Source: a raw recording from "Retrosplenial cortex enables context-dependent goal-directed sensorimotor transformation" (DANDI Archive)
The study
Thirsty head-fixed mice can lick for water after a brief single-whisker deflection only in one of two background noises, alternating every 20 trials; licking after a tone is always rewarded. The authors ask how context changes cortical activity flow from sensation to movement.

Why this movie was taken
One of many sessions in calcium-indicator mice or calcium-insensitive controls; not chosen for its content. Awake female, left dorsal cortex through cleared skull, widefield, no single cells. GCaMP6f in layer 2/3 excitatory neurons (line inferred; file says GFP): brighter means more population calcium, but blood volume also alters brightness. One dF/F panel, each pixel's 25th percentile subtracted, -1.9% black to +5.6% white; no haemodynamic, motion or bleaching correction. 15 raw frames averaged per frame (0.15 s), smoothed, enlarged 2x; pixels 27.8 µm. Anterior right, lateral up, midline bottom; top right corner is outside the brain and can flicker. Approximate atlas positions (x,y %): whisker S1 (36,42), whisker S2 (34,26), auditory (26,18), tongue/jaw S1 (61,41), tongue/jaw M1 (74,52), anterolateral motor (80,66), whisker M1/M2 (70,81), retrosplenial (43,90). Brown noise (whisker unrewarded). Events: 2.9 s whisker, no lick; 11.4 s whisker, lick ~11.9 s, no water; 19.2 s no stimulus, no lick; 28.0 s tone, lick ~28.4 s, water. Other movements unlisted.

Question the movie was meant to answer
Does cortical fluorescence change around stimuli, licks or at other times, and where and when?

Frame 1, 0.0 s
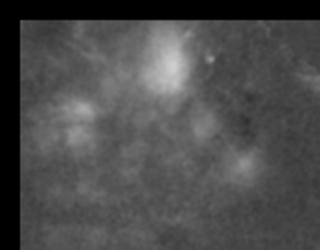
The system is the left dorsal cortex of an awake, thirsty mouse, in which layer 2/3 excitatory neurons probably carry GCaMP6f. When many of these cells fire together, calcium entry brightens the indicator, so each patch reports a local population, including its dendrites and axons, rather than single cells. In mice generally, a whisker deflection reaches whisker S1 and S2 through the thalamus within tens of milliseconds and can then spread to whisker motor cortex; licking engages anterolateral and tongue/jaw motor cortex, with sensory feedback to orofacial S1. Here brown noise signals that whisker-evoked licks earn nothing, while a tone still predicts water, so the trials probe where the same touch is or is not passed on toward licking.

Before the first listed stimulus, the cortex is already active in patches. The strongest lies laterally, anterior to whisker S2 and lateral to tongue/jaw S1, probably in orofacial somatosensory territory. Weaker foci sit near tongue/jaw S1, between tongue/jaw M1 and anterolateral motor cortex, and as a pair posterior to whisker S1. Whisker S1 itself shows no distinct focus. This pattern could accompany an unlisted facial movement or be spontaneous; uncorrected blood volume may contribute, and one frame cannot separate these.

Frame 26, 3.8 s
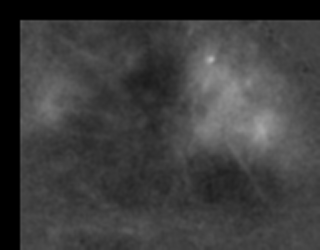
The orofacial cortex fires in repeated bursts before any listed event. Probable orofacial S1 and a focus just medial to tongue/jaw S1 peak at 0.45-0.6 s, with a smaller focus near auditory cortex and whisker S2; frontal cortex near tongue/jaw M1 then holds the signal to about 1.1 s. Orofacial S1 fires strongly again at 1.35-1.65 s with frontal cortex toward whisker M1/M2, and more weakly at 2.4 s, when probable visual cortex also brightens, and at 2.85 s. Facial movements or spontaneous activity could drive these.

After the deflection at 2.9 s, whisker S1 rises from about -0.5 to 1.1% and whisker S2 from 0 to 0.9% at 3.0-3.15 s, with neighbouring auditory and parietal cortex, and all are back near zero by 3.3 s. The place and delay fit a weak touch response, but one small rise on such a variable background cannot establish it. Activity is then concentrated anterolateral to tongue/jaw M1 and spreads through lateral orofacial cortex at 3.3-3.8 s, although the mouse does not lick. It might reflect touch, suppressed licking or another orofacial movement. Dimming medial to it and at the earlier lateral site could be reduced firing or blood-volume change.

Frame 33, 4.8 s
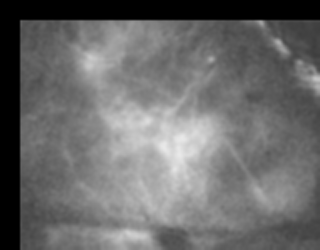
The cortex passes from brief whisker-frontal pulses into a broad sensorimotor burst, probably around an unlisted movement. Earlier frontal activity fades by 4.1 s as posterior cortex briefly brightens. At 4.2 s the anteromedial edge of whisker S1 and cortex anterior to tongue/jaw M1 are active together; both weaken at 4.35 s and return, stronger, at 4.5 s. This is over a second after the deflection and too late for a direct touch response, so self-generated whisking or other facial movement is more likely.

A focus just medial to tongue/jaw S1 joins at 4.5 s and intensifies at 4.7 s. Within about 0.15 s activity spreads posteromedially, probably into limb somatosensory cortex, with whisker S1, auditory and retrosplenial territories brightening too. In mice, body movements commonly recruit such widespread activity through motor signals, returning sensation and arousal. No lick is listed. Sharpened vessel lines and a bright brain edge at 4.8 s suggest tissue motion, so some of the widespread rise may be artefact.

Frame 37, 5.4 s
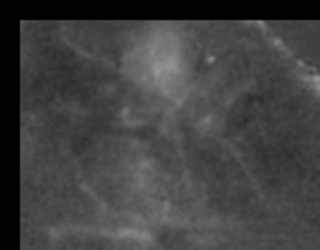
The widespread burst peaks near 5.0 s and then collapses, while one lateral population keeps its own time course. At the peak, whisker S1, probable limb somatosensory cortex, auditory cortex and retrosplenial territory are all bright, with a weaker frontal focus anterior to the whisker M1/M2 site. Co-activation of sensory and frontal motor areas fits an unlisted whisker or body movement. The frontal focus is largely lost by 5.1 s, parietal and somatosensory activity lingers to 5.3 s, and little remains by 5.4 s. This fits brief firing followed by calcium clearance, although movement of the tissue may have sharpened the rise and fall.

Laterally, anterior to whisker S2, probable orofacial somatosensory cortex becomes distinct by 5.3 s and is the main active patch at 5.4 s. It is the territory of the 0.6 s burst, so it may report facial movement or sensory feedback; no lick is listed. The darker surroundings could mean less firing or early blood-volume absorption.

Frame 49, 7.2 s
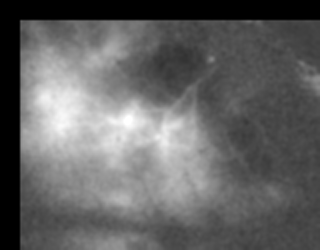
Without a listed stimulus or lick, the cortex moves from an orofacial-frontal state to a posterior sensory one. At 6.0 s probable orofacial S1 fires strongly again, together with a focus between tongue/jaw M1 and anterolateral motor cortex. This pairing fits a facial or jaw movement, but the lateral patch is lost by 6.3 s while frontal activity persists and spreads toward lateral orofacial territory by 6.9 s.

Whisker S1 and probable visual cortex begin to recover at 6.6 s. By 7.2 s both are intense, as is probable limb S1, while frontal activity has collapsed. Whisking or body movement with arousal could drive this, though bright vessel lines suggest some tissue motion.

Whisker and limb territories darken at 5.7-6.3 s, about a second after their 5.0 s burst, and the orofacial patch is dark by 7.2 s after its own. In other work, such delayed dips match blood-volume increases that absorb light, so this explanation gains weight, although reduced firing remains possible.

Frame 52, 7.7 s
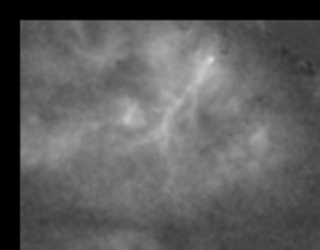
The posterior sensory burst ends in sequence rather than all at once, and activity then starts to return to orofacial and frontal cortex. Probable visual cortex is already fading at 7.4 s, while whisker S1 reaches its peak and probable limb S1 stays strong. These populations then drop sharply by 7.5 s, leaving a small remnant in whisker S1 at 7.7 s. This order could reflect whisking or body movement outlasting an arousal-related visual component, but no movement is listed.

As the posterior signal falls, frontal cortex is still dark at 7.5 s. By 7.7 s a modest focus appears between tongue/jaw M1 and anterolateral motor cortex, and the dark orofacial territory brightens. Much of this rise occurs within about 0.15 s, rapid for blood-volume recovery alone, so renewed firing probably contributes, perhaps with another facial movement. The branching bright line through this region follows a vessel, so tissue shift or altered light absorption probably adds to the local signal.

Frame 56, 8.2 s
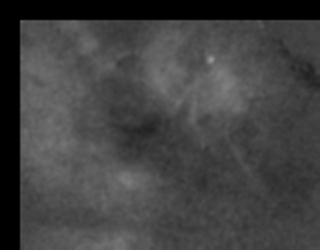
The cortex completes the return to orofacial and frontal activity, and then that state collapses too. At 7.8 s an anterior part of orofacial S1 and the focus between tongue/jaw M1 and anterolateral motor cortex peak together, joined by a weaker band, while the whisker S1 remnant shrinks. The pairing resembles 6.0 s, but its lateral centre lies about 0.7 mm further anterior, so it may be a related facial or jaw movement recruiting a different part of the face map rather than an exact repeat; no lick is listed. Posterior cortex dims sharply by 8.0 s. The frontal focus is largely lost between 8.0 and 8.2 s, whereas the lateral patch fades more slowly, perhaps because sensory feedback outlasts the motor signal.

Probable visual cortex recovers modestly at 8.1 s, followed at 8.2 s by a weak posteromedial parietal focus and retrosplenial territory. Whisker S1 and the cortex just anterior are now darkest, about 0.8 s after their peak, again fitting delayed blood-volume absorption, though reduced firing could contribute. The point that persists in the orofacial patch is probably a vessel feature, not local firing.

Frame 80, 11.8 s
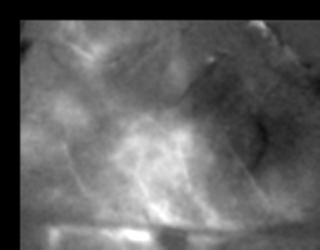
The cortex fires two orofacial-frontal bursts, switches to posterior sensory cortex, then enters a broad medial sensorimotor state around the unrewarded lick. Probable orofacial S1 bursts most strongly at 8.4 s with weaker frontal activity; it and the focus between tongue/jaw M1 and anterolateral motor cortex fire again at 9.0-9.5 s, the lateral signal moving anteriorly. Whisker S1, probable visual cortex and whisker S2 follow at 9.6-9.75 s. By 10.7 s whisker S1 is active, then a focus just medial to tongue/jaw S1 at 10.8-10.95 s. Dark branching vessels cross the recently active territories, strengthening the case for delayed blood-volume absorption.

The deflection at 11.4 s brings only a small whisker S1 change, about 0.5 to 1.0% by 11.55 s. Orofacial and frontal cortex fall to the display floor then. In a related task deflection briefly suppresses orofacial sensorimotor cortex [PMC8285666], but the same region was equally dark at 11.1 s, so absorption may explain it.

Probable limb S1 starts to rise at 11.7 s, before the registered lick, and is intense by 11.85 s, reaching only the edge of whisker S1. This fits body movement around licking better than touch. Frontal licking cortex shows no clear rise, which absorption could hide. Sharp midline and vessel edges indicate tissue motion, inflating part of the burst, especially its retrosplenial margin.

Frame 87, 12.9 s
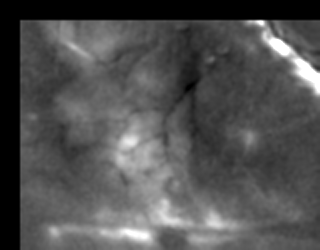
The limb somatosensory activity outlasts the unrewarded lick and shifts backward in a second pulse. Probable limb S1 is brightest near 12.0 s, just after the lick, with a weak rise in orofacial S1. By 12.3 s an anterior core dominates, perhaps forelimb S1, and it declines steadily. More posteromedial cortex, perhaps hindlimb or trunk, falls to about 2.4% and then rebounds to about 3.9% at 12.6-12.8 s, nearly its first peak, so this is renewed activity rather than simple decay. By 12.9 s the signal is strongest just medial to whisker S1. The sequence fits continuing limb or postural movement and its sensory feedback better than a brief tongue movement, but no such movement is listed.

Frontal licking cortex shows no clear rise around the lick. A small focus near tongue/jaw M1 is faint at 12.8 s and distinct at 12.9 s, perhaps a later orofacial movement. The bright brain edge that appears with it suggests tissue motion, so a firing origin is uncertain. Sharp dark vessels from 12.6 s in orofacial territory suggest blood-volume absorption or displacement. The nearly fixed midline strip is unlikely to be retrosplenial firing alone; a calcium-insensitive mouse from the same dataset shows a bright midline around licking too.

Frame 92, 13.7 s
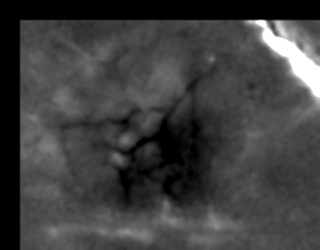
The limb somatosensory burst now gives way to what is probably its vascular response. From 13.1 s a branching pial vessel network over probable limb S1 darkens smoothly and its dark branches broaden. By 13.7 s the darkness has spread into the tissue between them, deepest around the forelimb-like core that dominated at 12.3 s. In other work, active cortex dilates its arterioles within about 1-2 s, and the extra haemoglobin absorbs both excitation and emitted light. The match in place, the delay of about 1.5 s after the 12.0 s peak and the nearly fixed vessel paths favour this over tissue shift, though falling calcium probably adds to the dimming.

Two small patches just medial to whisker S1 stay relatively bright between vessels but fade, so residual firing there is possible. The tongue/jaw M1 focus is gone by 13.3 s, and auditory territory dims too. Orofacial S1 recovers only modestly by 13.7 s, without a clear new burst.

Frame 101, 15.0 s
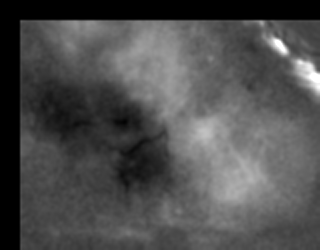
The vascular response over probable limb S1 reaches its greatest extent, and then the orofacial-frontal state returns with no listed stimulus or lick. Between 13.7 and 13.8 s the dark territory becomes a nearly uniform field at the display floor, which hides its true depth. Falling calcium may contribute, but the step need not mean that firing stopped: cortex beside it loses about 1% in 0.15 s, a speed that blood or movement alone reaches in a calcium-insensitive mouse from the same dataset. The darkest zone then retreats backward, roughly repeating the burst's anterior-to-posterior path 1.5-2 s later, which supports a vascular part; it recovers slowly through 15.0 s.

By 14.4 s probable orofacial S1 and frontal cortex near tongue/jaw M1 rise together. The lateral patch peaks at 14.7 s and weakens by 15.0 s, while activity strengthens just medial to tongue/jaw S1 and between anterolateral motor cortex and whisker M1/M2. A facial or jaw movement may drive both, but here frontal activity lasts longer, the reverse of 8.2 s, so sensory feedback is not consistently the later phase. Whisker S1 and cortex behind it darken, perhaps from reduced firing or spreading blood-volume change.

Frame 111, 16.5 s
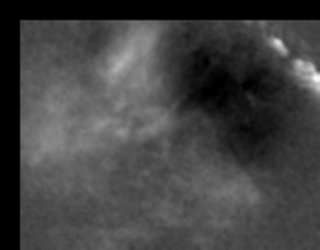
Orofacial sensorimotor cortex keeps firing in uneven pulses, then collapses as posterior cortex recovers; no stimulus or lick is listed. A focus just medial to tongue/jaw S1, anterior orofacial cortex lateral to it and frontal cortex near tongue/jaw M1 and anterolateral motor cortex are bright together by 15.5 s and strongest at 15.6 s. They weaken at 15.8 s, then partly rebound, the focus near tongue/jaw S1 holding about 4% at 15.9-16.1 s. Repeated facial or jaw movements could drive this, although spontaneous activity remains possible.

Between 16.2 and 16.5 s, lateral orofacial and anterolateral frontal cortex drop to deep darkness. That speed suggests firing stopped, exposing blood-volume absorption already building. The more posterior lateral patch, active near 15.0 s, is already dark at 16.1 s, which supports a delayed vascular part. Yet the strongest focus, near tongue/jaw S1, is not the darkest site, so absorption does not simply mirror local firing.

Whisker S1 and probable visual cortex brighten modestly, with a band near whisker S2 and auditory cortex. Renewed firing and blood-volume recovery may both contribute, and streaks along vessels suggest some tissue shift.

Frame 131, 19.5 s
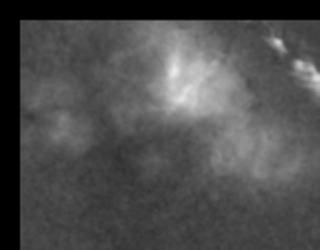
The cortex swings through another limb-then-orofacial sequence, and its strongest orofacial burst here comes in a catch trial with no stimulus and no lick. At 17.0 s probable limb S1 fires, with a lateral strip anterior to whisker S2 and a midline retrosplenial patch, perhaps reflecting a body movement. By 17.6 s that burst is gone and probable visual cortex is the brightest area. Orofacial S1 then brightens by 18.0 s, weakens by 18.5 s and gives way by 19.1 s to small foci near tongue/jaw S1 and at the lateral edge.

Medial-frontal cortex beside the earlier limb burst is dark at 18.0-18.5 s, 1-1.5 s later, consistent with blood-volume absorption, though only partly overlapping it.

By 19.5 s, 0.3 s after the blank trial, orofacial S1 is intense and cortex around tongue/jaw M1 and anterolateral motor cortex has brightened. This pairing therefore needs neither touch, tone nor a registered lick; facial movement or spontaneous activity could drive it, so similar activity after a stimulus cannot be credited to that stimulus from timing alone.

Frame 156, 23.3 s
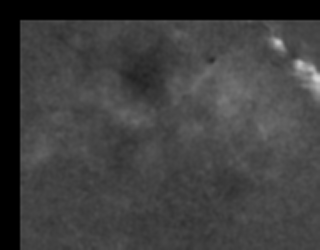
Orofacial cortex reaches the strongest burst so far in this lick-free catch trial, then activity shifts to whisker-related and medial frontal areas. At 20.1 s orofacial S1 exceeds the display ceiling while cortex between tongue/jaw M1 and anterolateral motor cortex strengthens. By 20.6 s the lateral burst has collapsed and frontal activity has dipped; frontal cortex brightens again at 20.7-20.9 s, centred about 0.8 mm more medially. Orofacial S1 is darkest at 21.3 s, about 1.2 s after the peak and on the same site, supporting delayed blood-volume absorption added to falling calcium.

A focus in whisker S1 is present by 21.2-21.3 s. Orofacial S1 rebounds within 0.3 s of its low point, and by 21.9 s cortex between it and whisker S2 is active with whisker S1 and a frontal focus just lateral to the whisker M1/M2 site. The rebound is too quick for vascular recovery alone, so neurons there probably fire again. At 22.5-22.7 s whisker S1, neighbouring orofacial cortex and this frontal focus are active together, which fits self-generated whisking with facial movement, though neither is listed; no deflection was given. By 23.3 s only a weak whisker S1 remnant survives, and cortex near S2 and the frontal site is slightly dark, probably another vascular aftermath.

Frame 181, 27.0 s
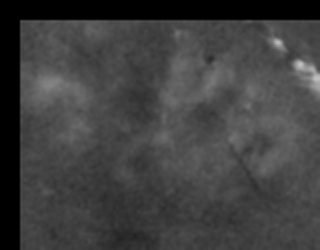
With no listed stimulus or lick, the cortex runs two orofacial-frontal bursts in quick succession. A site just medial to tongue/jaw S1 is active at 23.9 and 24.4 s, joined by a focus between there and whisker S1, perhaps limb or facial S1. By 25.2 s activity is stronger in orofacial S1, with a weak band reaching whisker S1, and a frontal focus appears between tongue/jaw M1 and anterolateral motor cortex. Both main populations peak at about 25.7 s, again fitting a facial or jaw movement. They are nearly silent together by 26.1 s, then both return at 26.4-26.6 s, the lateral one now only in anterior orofacial cortex, and fade by 27.0 s. This paired stop and restart favours a shared drive over frontal activity merely outlasting its partner.

The more medial site active at 24.4 s is dark at 25.8 s, and a dark core and vessel mark the frontal site by 27.0 s, about 1.3 s after its peak; both delays fit blood-volume absorption. Posterior cortex, probably lateral visual, now brightens modestly.

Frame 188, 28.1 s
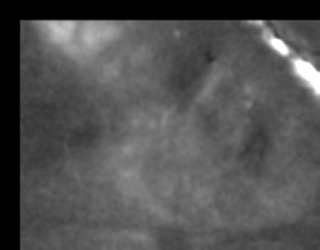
The tone has reached auditory cortex: at 28.1 s, about 0.1 s after onset and before the listed lick, two neighbouring patches brighten abruptly in and just posterior to auditory territory. They were not distinct at 27.9 s, and the rise of about 2.4% in 0.15 s is too fast for absorption recovery alone; two auditory fields firing together is likely. This is the clearest stimulus-matched response so far. Weaker brightening across whisker and probable limb S1 could reflect arousal or movement preparation, but the bright brain edge and midline streaks suggest tissue motion contributes.

Before the tone, orofacial S1 fires at 27.3 s and peaks at 27.5 s, spreading anteriorly to tongue/jaw S1, with a weaker frontal rise, then fades by 27.9 s, perhaps with facial movement. Frontal cortex is dark at 27.2-27.3 s, rises about 1.8% with that burst, and is relatively dark again between tongue/jaw M1 and anterolateral motor cortex at 28.1 s. Licking cortex thus shows no clear tone-related rise yet. Probable visual cortex falls sharply by 27.6 s, suggesting its firing stopped, perhaps with added absorption.

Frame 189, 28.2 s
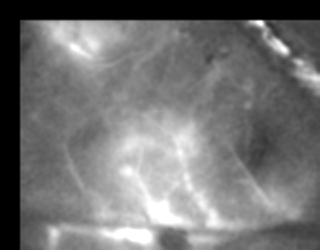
Limb and medial sensorimotor cortex now join the auditory response, about 0.2 s after the tone and before the registered lick. Auditory cortex stays active as its two patches broaden and nearly merge, consistent with continued sound-evoked firing. Within 0.15 s, two diffuse foci appear in probable limb S1, one just medial to whisker S1 and one medial to tongue/jaw S1. A similar medial burst came just before the unrewarded lick at 11.7-11.9 s, so it probably reflects body movement accompanying lick initiation or arousal rather than the tone or reward itself.

The sharp bright vessels and saturated midline margin indicate tissue motion or blood-volume change; a calcium-insensitive mouse from the same dataset shows both around licks, but not this focal, fast limb rise. Only the diffuse limb signal is reasonable evidence of firing; the retrosplenial-edge brightness is not.

Cortex near the whisker M1/M2 site brightens modestly, perhaps with whisking, though a bright vessel runs into it. Tongue/jaw M1 barely changes, and cortex between it and anterolateral motor cortex stays relatively dark, so no licking-motor rise is visible yet, although lingering blood absorption could hide one.

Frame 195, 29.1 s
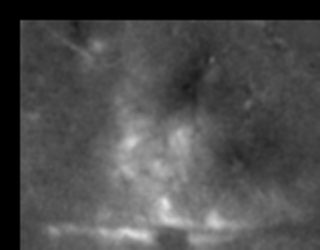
Auditory cortex ends its tone response as limb somatosensory cortex takes over around the rewarded lick. The auditory patches weaken from 28.4 s and are mostly gone by 28.7 s, fitting a brief onset response. Probable limb S1 peaks at 28.4 s, strongest just medial to whisker S1. By 28.7 s activity is concentrated just medial to tongue/jaw S1, perhaps in forelimb S1, and by 29.1 s it has broken into weaker patches farther back. A similar anterior-then-posterior order followed the unrewarded lick, so it probably reflects lick-associated limb or postural movement rather than water itself.

Orofacial S1 brightens modestly at 28.5 s, perhaps from tongue or jaw feedback, then is dark by 29.1 s, probably as calcium falls and blood absorption builds. Tongue/jaw M1 never clearly rises; its lingering darkness could hide firing. Brain-edge brightness is largely gone by 28.5 s and vessel lines fade later, so tissue motion probably inflated the peak, while the diffuse limb patches that outlast them better support firing.

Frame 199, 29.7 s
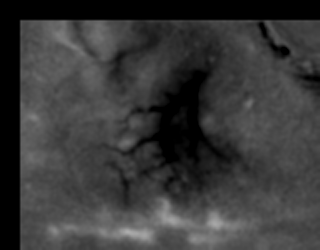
The limb somatosensory burst gives way to what is probably its vascular response, as it did after the unrewarded lick. Lateral pial trunks and their branches over probable limb S1 darken from 29.3 s, then broaden. By 29.7 s the tissue between the trunks has dropped to the display floor, about 1 s after the forelimb-like core fired. Fixed branch paths and progressive widening favour arterial dilation and extra haemoglobin over tissue shift; falling calcium probably adds to the loss. Large trunks darken first perhaps because they hold more blood, so this order need not show where dilation began. The same network darkened after 12.0 s, so the response does not depend on water.

Auditory cortex shows its own candidate: a vessel beside it darkens from 29.6 s, about 1.5 s after the tone response. Small patches medial to whisker S1 dim, so any remaining firing is weak. Tongue/jaw M1 loses its earlier darkness, probably through blood-volume recovery, without a clear licking burst. Dark vessels at the anterolateral edge could include slight motion.

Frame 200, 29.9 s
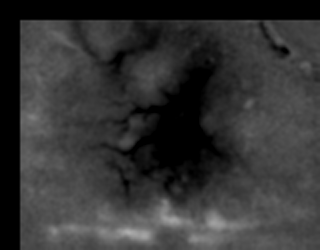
The vascular response over probable limb S1 is still building, about 1.2 s after the forelimb-like core fired. The last islands of tissue between the pial trunks have now reached the display floor, so the true depth of the loss is hidden. The darkness also spreads laterally toward orofacial S1, active at 28.5 s. Thin branches reaching posteriorly into whisker S1 darken along fixed paths, probably as dilation and extra haemoglobin involve smaller vessels. The two patches medial to whisker S1 dim further, more like falling calcium and encroaching absorption than renewed firing.

Auditory cortex dims as the vessel beside it darkens and broadens toward whisker S2, nearly 2 s after tone onset, strengthening the case for its own vascular aftermath. Cortex anterior to whisker S2 holds its brightness while its neighbours dim; weak orofacial firing may offset absorption there, but it is not a clear burst. Frontal licking cortex shows no focal rise. Dark vessels at the anterolateral edge have largely cleared within 0.15 s, supporting slight motion there.

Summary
In the left dorsal cortex, excitatory populations fire in regional combinations, and GCaMP brightness mixes that firing with blood absorption. Orofacial S1 and cortex between tongue/jaw M1 and anterolateral motor cortex repeatedly brightened together without listed events (6.0, 7.8, 9.0-9.5, 14.4, 25.7 and 26.6 s), most strongly in orofacial S1 during the catch trial (20.1 s). They probably share a facial or jaw drive, though the lateral centre shifted within the face map. At other times activity moved to posterior sensory cortex (5.0, 7.2-7.4, 9.75 s) or to whisker S1 with orofacial and medial frontal foci (22.6 s), perhaps with whisking.

Probable limb S1 burst around both licks (11.7-12.9 and 28.2-29.1 s), its activity passing from a forelimb-like core to more posterior cortex. Auditory cortex brightened about 0.1 s after the tone (28.1 s). Pial vessels and then tissue over limb S1 darkened from 13.1 and 29.3 s, probably as dilation brought in light-absorbing haemoglobin while calcium fell. The movie ends with this response still building at 29.9 s.

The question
Partly. Fluorescence changed around events and at least as strongly between them. The clearest stimulus-matched change is in auditory cortex after the tone (28.1-28.2 s, mostly gone by 28.7 s). After the first deflection, whisker S1 and S2 rose weakly at 3.0-3.15 s (S1 from -0.5 to 1.1%), but whisker S1 rose about as much after the blank trial (0.1 to 1.5%, 19.35 s), so a touch response is possible, not shown; the second deflection gave still less. The same mouse's whisker S1 reached 3.0% after a deflection in another clip. Limb S1 rose around both licks, rewarded or not, starting before each registered lick; tongue/jaw M1 showed no clear lick-related rise, perhaps masked by absorption. Catch-trial orofacial activity (19.5-20.1 s) shows that timing alone cannot assign cause. One or two trials per type, one context, unlisted movements, tissue motion and uncorrected blood volume prevent conclusions about how context routes activity.

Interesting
1. Probable limb S1, rather than tongue/jaw M1, dominated around both licks and began before they registered (11.7, 28.2 s). A calcium-insensitive mouse from the same dataset also showed bright vessels, midline and diffuse brightening around licks, but no such fast, focal limb rise, so part of the signal is probably firing. Postural or forelimb movement may accompany licking. Confidence is moderate for the pattern, low for the cause, with only two licks. Paw and body video, with forelimb mapping and many aligned licks, would test it.

2. The vascular response followed limb S1 activity with similar branches and a 1-2 s delay, without needing water (13.7, 29.7-29.9 s). The calcium-insensitive mouse darkened over overlapping sensorimotor cortex about 2 s after its licks, so comparable loss does not require calcium to fall. In other work, arteries inside limb somatosensory cortex dilate selectively during locomotion [PMC7556878], which makes local neurovascular coupling likely, although movement-linked arousal could contribute. Confidence is fairly high for blood absorption, moderate for local origin. Haemoglobin imaging at two wavelengths in the same mouse would separate it from falling calcium.

3. Orofacial S1 and frontal cortex were often active together and could stop and restart together (26.1-26.6 s), but either could outlast the other: lateral at 8.2 s, frontal at 15.0 s and, more medially after a dip, at 20.7 s. They may share a drive yet be separately sustained by motor commands and sensory feedback. Confidence is low to moderate, because absorption distorts decay. Facial video, haemodynamic correction and silencing each area would test this.

